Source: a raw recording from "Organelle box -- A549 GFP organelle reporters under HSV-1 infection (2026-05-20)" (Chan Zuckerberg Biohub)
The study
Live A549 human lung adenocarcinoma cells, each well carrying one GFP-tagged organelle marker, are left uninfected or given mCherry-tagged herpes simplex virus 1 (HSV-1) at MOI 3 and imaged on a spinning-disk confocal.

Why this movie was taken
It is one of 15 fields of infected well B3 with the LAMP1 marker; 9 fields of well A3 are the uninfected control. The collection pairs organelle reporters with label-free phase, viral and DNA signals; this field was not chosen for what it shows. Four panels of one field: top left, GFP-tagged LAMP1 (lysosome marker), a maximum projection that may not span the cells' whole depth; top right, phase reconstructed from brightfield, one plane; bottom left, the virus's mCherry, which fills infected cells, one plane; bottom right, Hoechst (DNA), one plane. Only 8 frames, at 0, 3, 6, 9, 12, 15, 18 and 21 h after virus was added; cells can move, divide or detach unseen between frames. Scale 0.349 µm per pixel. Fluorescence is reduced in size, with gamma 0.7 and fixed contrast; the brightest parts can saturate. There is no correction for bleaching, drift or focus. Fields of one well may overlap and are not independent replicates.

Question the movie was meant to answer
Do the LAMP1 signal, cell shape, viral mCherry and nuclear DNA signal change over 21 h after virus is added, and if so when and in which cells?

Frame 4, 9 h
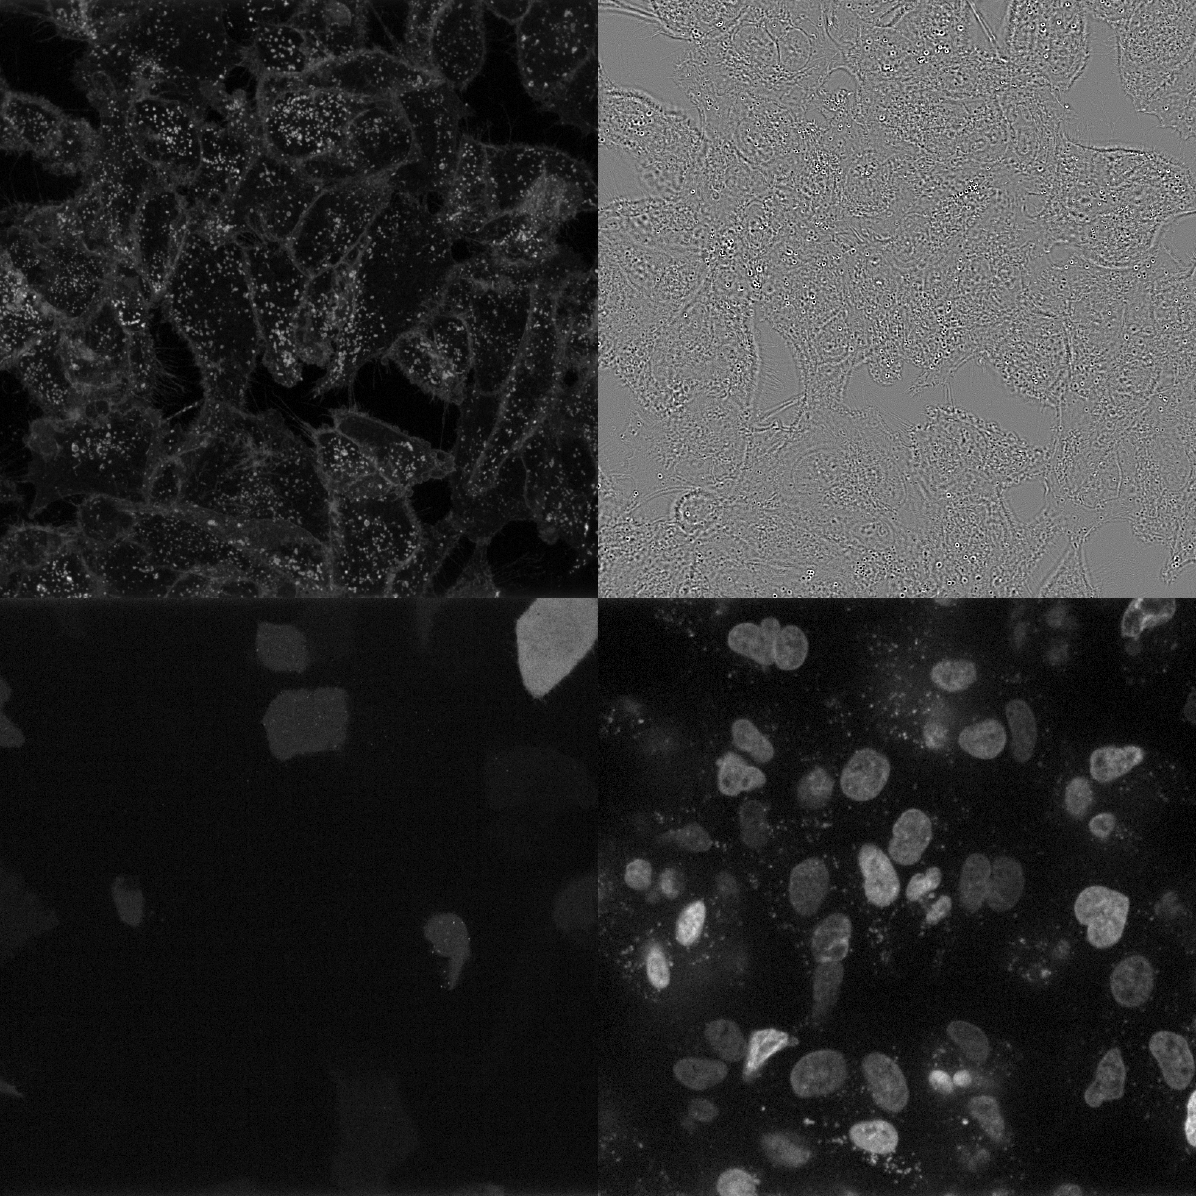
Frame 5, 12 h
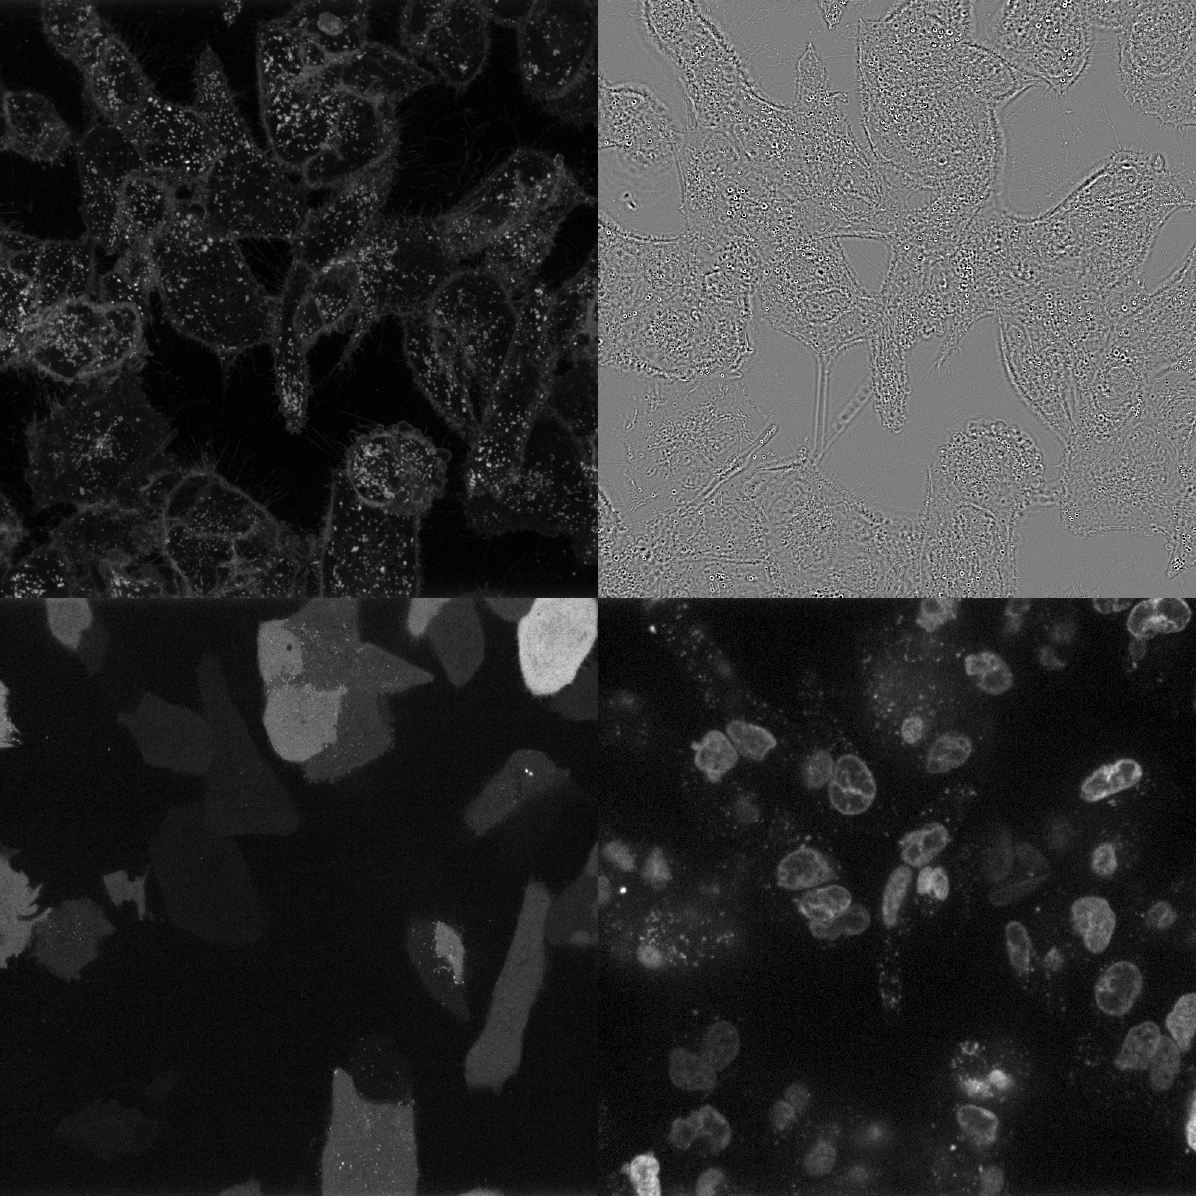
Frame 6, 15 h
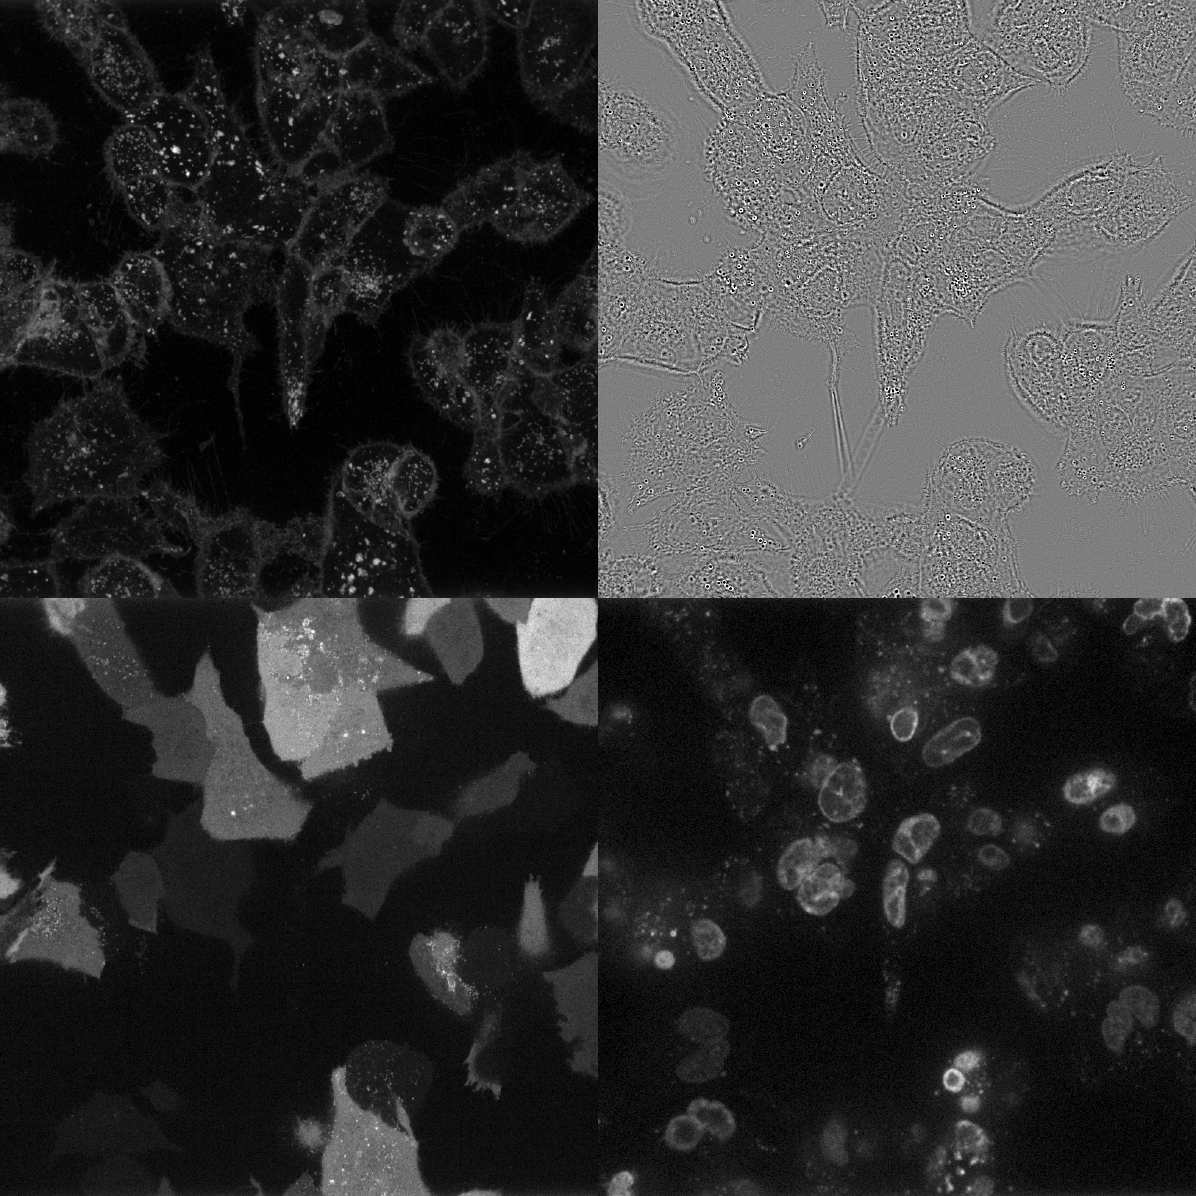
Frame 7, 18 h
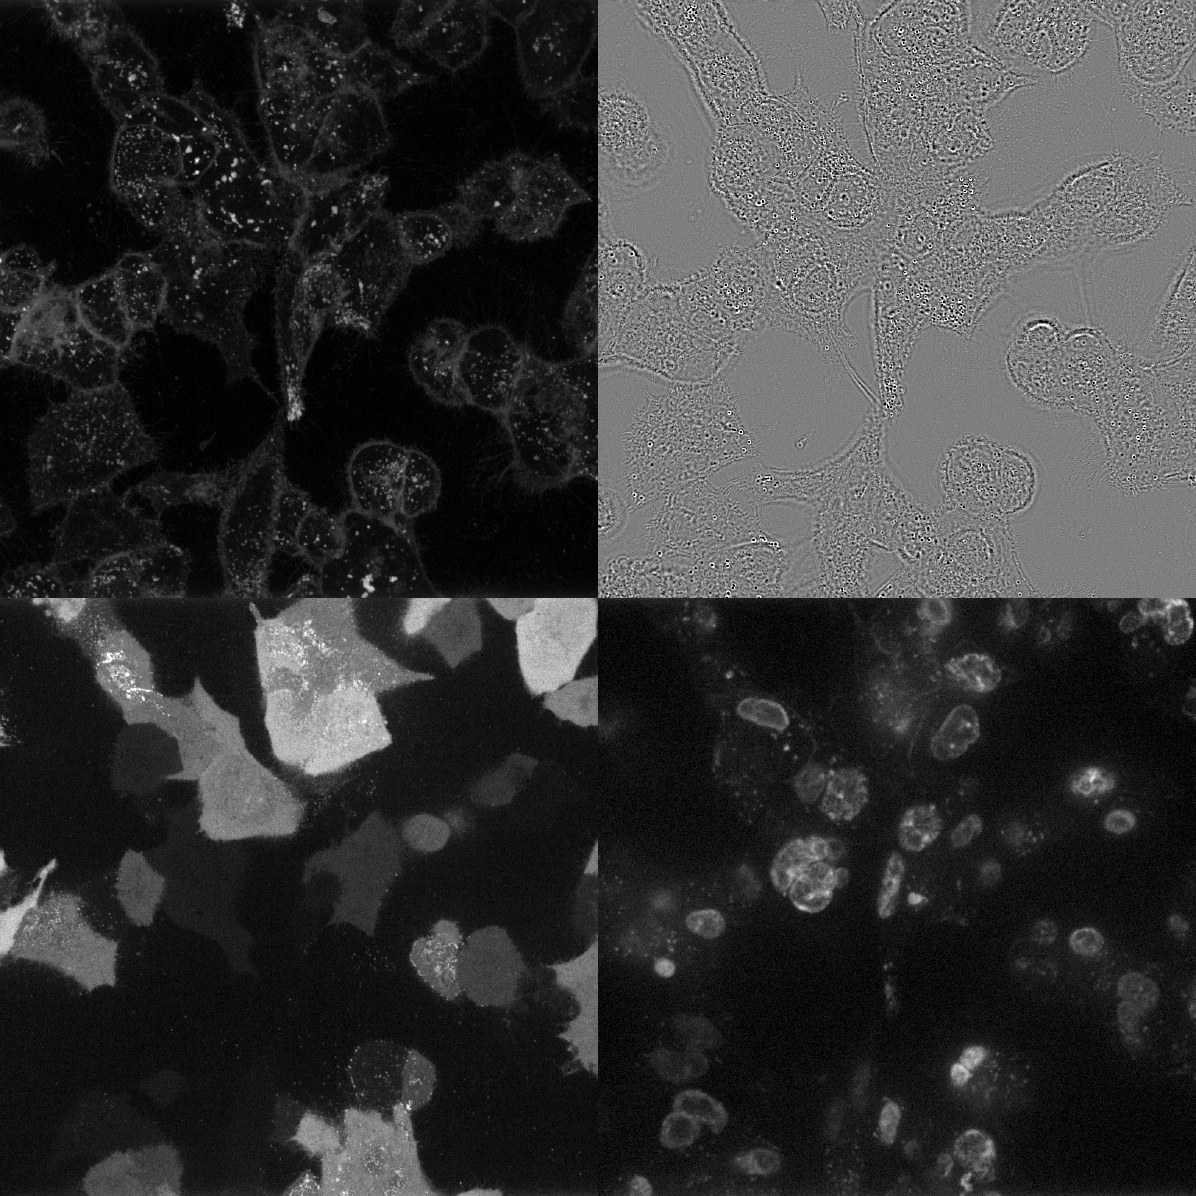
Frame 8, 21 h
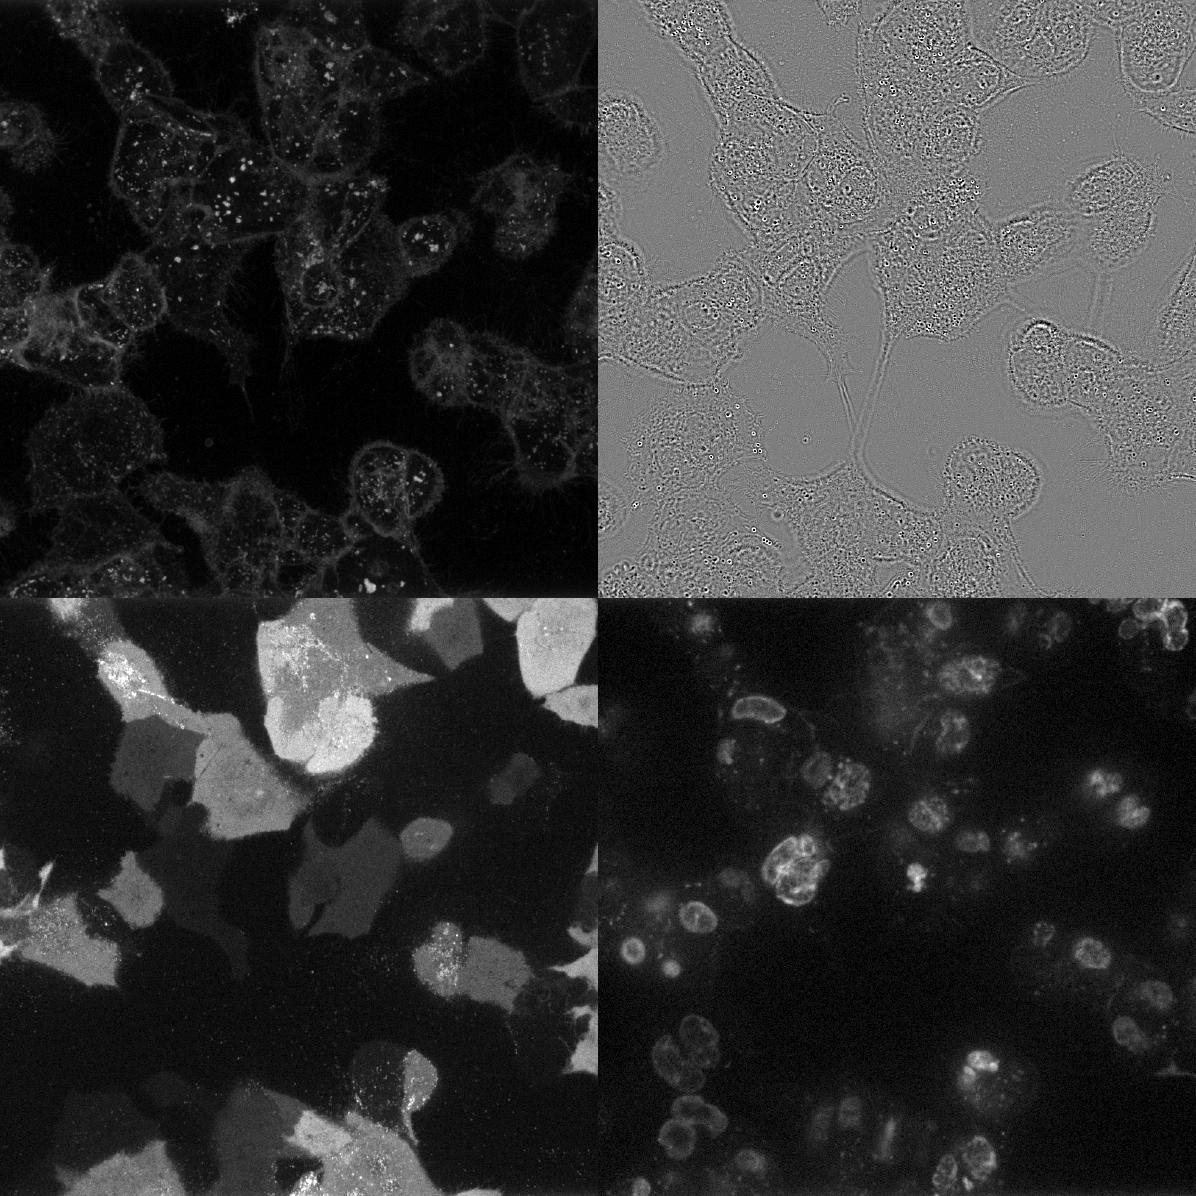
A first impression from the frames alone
Neighbouring nuclei draw together into one compact rosette of lobed, partitioned chromatin. At 12 h two or three adjacent nuclei, each split by Hoechst strands, can still be told apart. At 15 h they form a tight multi-lobed cluster, and by 18-21 h they look like a single rosette of bright-rimmed lobes, while mCherry stays weak there. Such gathering could mean a multinucleate cell, local cell fusion (known for some HSV-1 strains), crowding as the island contracts, or one nucleus becoming lobed as compartments expand. The notes called this one partitioned nucleus and argued against fusion only in the upper island.

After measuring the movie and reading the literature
Nuclei of one multinucleate infected cell pack together
In one herpes-infected lung cancer cell that seems to hold two or three nuclei from 9 hours on, the nuclei come to lie against each other as a compact lobed cluster by 18-21 hours; one similar cell in another field does the same, two other infected multinucleate cells do not, and the cause is untested.

The first reader saw neighbouring nuclei gather into a rosette. It is there, in one cell of this movie. At 9 h one nucleus is clearly apart from a second body that may be one or two nuclei; at 12 h a thin gap remains; by 15 h all touch, and at 18-21 h they look like one bright-rimmed lobed body. The convex hull falls at each of four fixed thresholds, for example 858 to 529 µm2. The timing differs from the reader's: most gap closing happens between 9 and 12 h, and later the nuclear footprint itself shrinks.

What could not be tested limits the rest. Lineage before 9 h is lost, DNA is one plane, and no uninfected cell with spread nuclei was found. A single optical section could make stacked or tilted nuclei look smaller and closer, and rising Hoechst would fit that. Frames are 3 h apart; no averaging was used in the images.

Within those limits, the group lies in one cell. LAMP1 peaks between nuclei are 18-22 at 9 h and 18-21 at 12 h, against 38-58 at real borders, and mCherry is even across the group at 12 h but steps at a neighbour. At 15 h this LAMP1 contrast weakens (31 against 40), and a projection can miss a thin membrane. Fusion during the rosette's formation is disfavoured; fusion before 9 h is not excluded, and the strain is not recorded.

The behaviour is not general. Of four multinucleate cells with visible mCherry, two compacted (this one, and a trinucleate cell in B_3_12, hull 825 to 496), one spread (483 to 730) and a five-nucleus cell barely changed (2450 to 2356, to 18 h). A further pair had mCherry too near background to count. The one control pair also shrank somewhat (494 to 428), with a box-edge contact in some frames. Neither of two uninfected movies showed a bright-rimmed rosette, but this does not show that infection drives the gathering.

Cause is inferred. The measured part of the cell loses 24% of its area over 12-21 h, and the hull 29% at a fixed threshold, so crowding by retraction is enough for the later phase; the 9-12 h approach has no cell-area measurement. Rims and lobes fit known chromatin displacement by HSV-1. The nearest paper opened, PMC6832731, treats single nuclei; a short time course in two cells is what remains. I judge it a real, ordinary event, a new case of a known kind, and not evidence for fusion.

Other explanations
1. Fusion before 9 h, probability 0.12. For: lineage is untraceable, strain not recorded. Against: no border already at 9 h; sharp mCherry steps with bright neighbours last from 12 to 21 h. That does not exclude an earlier local fusion.
2. Fusion while the rosette forms (12-21 h), probability 0.03. Against: one mCherry level and no LAMP1 border at 12 h.
3. Separate cells overlapping in projection, or nuclei crossing focus, probability 0.12. For: single-plane Hoechst, dim trailing body, rising Hoechst, shrinking footprint. Against: even single-plane mCherry, one LAMP1 outline, cluster kept over three frames.
4. One nucleus becoming lobed, probability 0.05 for the whole group. Against: separate nuclei at 9 h and a gap at 12 h. It does apply inside nuclei: the upper one is lobed at 15 h.
5. Threshold, dimming or saturation artefact, probability 0.03. Against: four fixed thresholds and integrated Hoechst.
Active cytoskeletal gathering is an untested mechanism compatible with the main account.

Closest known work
Nearest opened: PMC6832731 (passages). Same: HSV-1 compartments enlarge and chromatin is marginalised at similar times. Differs: single nuclei, Vero nuclear volume rises by 12-16 h, no clustering; here projected footprint falls. What is left: a time course of nuclei coming into contact in two multinucleate cells.
PMC13556964 (passages): review of syncytium-forming HSV-1, multinucleated giant cells by fusion. Differs: no fusion seen here.
PMC13757682 (passages): review of HSV-1 nuclear remodelling; passages searched do not mention nuclei gathering.
PMC2882321 (passages): ICP0 dismantles microtubules; relevant to mechanism only.
PMC6199859 (passages): staurosporine-induced polynucleated A549 cells; significant fraction in treated but not untreated cultures, so it does not support spontaneous multinucleation here.
PMC5378911, PMC8673650: abstracts only, chromatin marginalisation.
Nuclear moulding in herpetic giant cells is textbook cytology from established knowledge; no opened paper was used to verify it.

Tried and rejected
First field-overlap test was invalid (fixed edge pattern, zero shift for all pairs); redone with edges cropped: 7.9-12.8 for all pairs, 15.8 synthetic 25% overlap, 33.5 true match. Small overlaps are not excluded.
First cell-area segmentation leaked, replaced by a box covering y>240 only.
Scaled-threshold areas were replaced as main evidence by fixed thresholds. The B_3_12 trinucleate hull at 18 h was 673 with a neighbouring object in the box and 539 after excluding it.
Hull boxes are hand-placed, not blind, and some touch an edge: main rosette 9 h (1 px), B_3_12 trinucleate 12 h (25), B_3_12 pair 18 h (40), main pair 9, 12, 18 and 21 h, control 12, 15 and 18 h. The main-pair 9 h box includes part of a neighbour.
The five-nucleus cell was not measured at 21 h. My earlier count, 2 of 5 infected cells, is withdrawn: one pair lacks clear mCherry.

